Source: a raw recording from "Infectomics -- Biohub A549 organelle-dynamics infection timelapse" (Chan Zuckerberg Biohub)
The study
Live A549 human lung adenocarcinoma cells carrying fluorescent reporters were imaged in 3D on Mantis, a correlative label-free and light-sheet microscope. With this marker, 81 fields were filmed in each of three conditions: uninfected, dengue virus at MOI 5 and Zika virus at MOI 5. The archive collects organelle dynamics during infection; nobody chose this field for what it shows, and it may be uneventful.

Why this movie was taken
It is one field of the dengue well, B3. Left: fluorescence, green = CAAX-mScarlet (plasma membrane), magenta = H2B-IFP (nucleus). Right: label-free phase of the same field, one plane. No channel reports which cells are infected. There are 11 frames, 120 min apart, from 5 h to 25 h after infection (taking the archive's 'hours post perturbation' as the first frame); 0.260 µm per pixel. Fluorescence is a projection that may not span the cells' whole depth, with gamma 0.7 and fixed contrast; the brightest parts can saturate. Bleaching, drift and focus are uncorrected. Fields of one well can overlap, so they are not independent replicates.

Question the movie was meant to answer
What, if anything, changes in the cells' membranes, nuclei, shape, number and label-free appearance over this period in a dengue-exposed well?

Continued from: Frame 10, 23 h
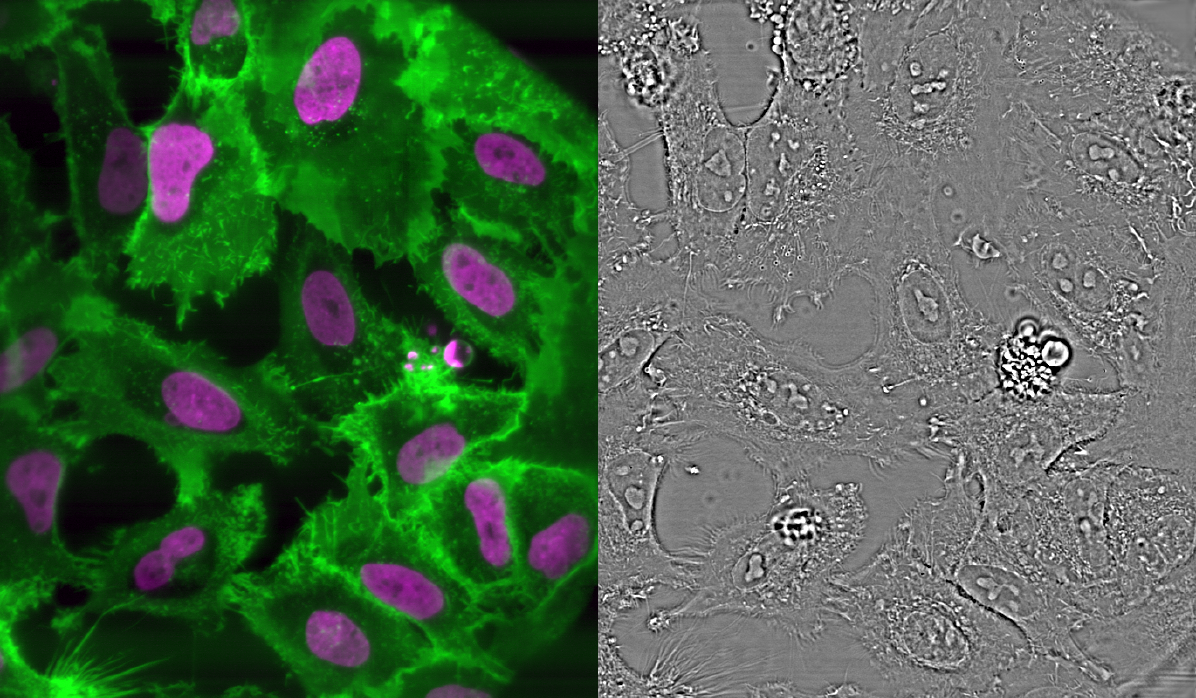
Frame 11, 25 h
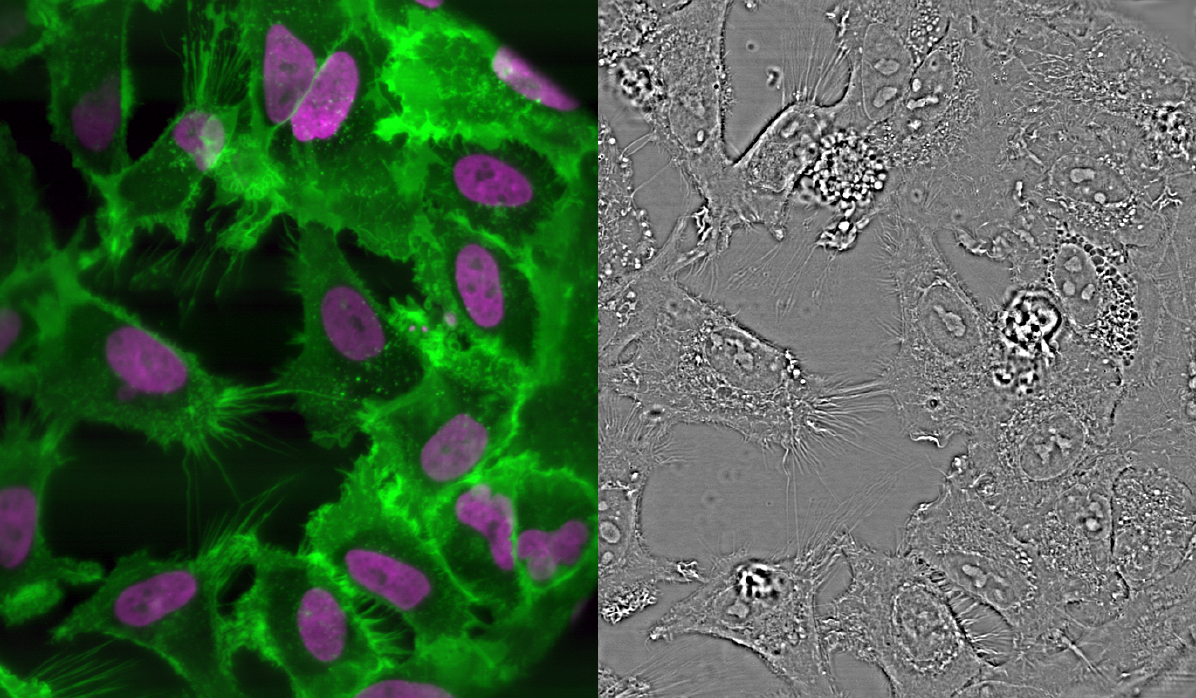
The sheet has torn open further at its centre, and a probable third death helps explain it. The cell with the brightest nucleus, flat at 23 h, is gone. Over its former footprint sits a refractile, densely blebbed mass about 25 µm across, with CAAX-rich vesicles and retraction fibres fanning over bare substrate. It has probably contracted and blebbed like the cell at 19 h. Only a faint H2B haze remains, which lifting above the projected depth could explain, and the cell having left view is not excluded. A smaller-nucleus cell has moved in beside the mass.

The central cell's nucleus has shifted about 18 µm and its rebuilt bridge to the lower neighbour has broken, leaving retraction fibres at its trailing edge, as expected when traction outpulls contacts. That neighbour's dumbbell nucleus is now a smooth rod, so the constriction was reversible.

The earlier apoptotic cell has lost most of its H2B, with a few small spheres left, but its refractile corpse persists. The cell beside it now holds a honeycomb of phase-visible vacuoles around an intact nucleus; macropinocytosis, corpse uptake or infection-related stress could each cause this. Two lower-right nuclei have become more deeply lobed, with nucleoli still visible. Most cells remain spread, and no signal here identifies infected cells.

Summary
A549 cells divide and migrate by balancing actin-driven protrusion, adhesion and contractile pull. At 5 h the culture was sparse and mostly well spread, with one metaphase-like cell whose probable daughters were flat by 7 h. A second cell rounded at 11 h, and its probable daughters had respread by 13 h. A third division was inferred at 19 h from two small nuclei sharing about three-quarters of their predecessor's H2B. Anaphase was never caught.

Division and immigration raised the nuclei in view from about ten to about sixteen by 13 h, with little net gain afterwards. Bare substrate fell from about 40% of the field to 2% at 19–21 h, then rose to 9% at 25 h. Contacts formed around 11–13 h, one cell was drawn into a stalk at 15 h and respread by 17 h, and the central gap reopened at 21–25 h.

A loose, probably dead body appeared by 9 h and moved over the sheet. Clearer deaths came late: a blebbing cell at 19 h, an apoptosis with H2B spheres at 23 h, and at 25 h a probable third, when the brightest-nucleus cell was replaced by a blebbed mass with retraction fibres. At 25 h a neighbour of the apoptotic corpse was vacuolated, while most cells kept intact nuclei and nucleoli.

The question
The movie answers this partly. Cell number rose early, and membranes were continually remodelled through ruffles, stalks and retraction fibres. Some nuclei were lobed, budded or waisted, but abnormal nuclei existed at 5 h, and lobed and budded nuclei also occur in uninfected fields, so they are not a dengue sign. The changes that stand out are late: blebbing deaths (19–25 h), a vacuolated cell (25 h) and a reopened gap.

In three uninfected fields the sheets closed, divisions continued and no comparable blebbing corpse was seen at 17–25 h. Two other fields of the dengue well did show blebbed masses late, one of them several at 23–25 h, and the other also held a honeycomb-vacuolated cell at 25 h. Their gaps stayed nearly closed, so the reopening is local. Late death and vacuolation therefore fit a dengue effect. They do not prove it: there is one well per condition, fields of a well are not independent, and infected cells are unmarked. In other work, A549 cells given dengue virus type 2 at the same MOI were all infected at 28 h yet looked like mock cells (PMC3966871), so normal-looking cells here may also be infected.

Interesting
1. A nucleus was waisted at 21–23 h, then became a smooth rod at 25 h as its cell lost the bridge to its neighbour. Reversible actomyosin squeezing is plausible, with moderate confidence; pressure from the dead body lying against it or rotation in projection could contribute. Fast 3D imaging of nucleus and actin, with myosin inhibition or laser-cut bridges, would test it.

2. The cell beside the apoptotic corpse held a honeycomb of vacuoles at 25 h, and a second such cell appeared at the same hour in another field of this well, but none was seen in three uninfected fields. That makes infection-related stress more plausible than chance corpse uptake or macropinocytosis, though two cells are few. Dextran uptake, ER, lysosome and phosphatidylserine labels, then dengue NS3 or dsRNA staining, would separate these causes.

3. Two neighbouring lower-right nuclei, probably sisters from the division inferred at 19 h, were irregular by 21 h and deeply lobed at 25 h. A shared mitotic error or faulty nuclear envelope reassembly could do this; crowding is an alternative. An uninfected field also shows lobed nuclei after a mitosis, so infection is not needed. Five-minute imaging through mitosis, with lamin and DNA-damage staining in infected and uninfected wells, would test it.

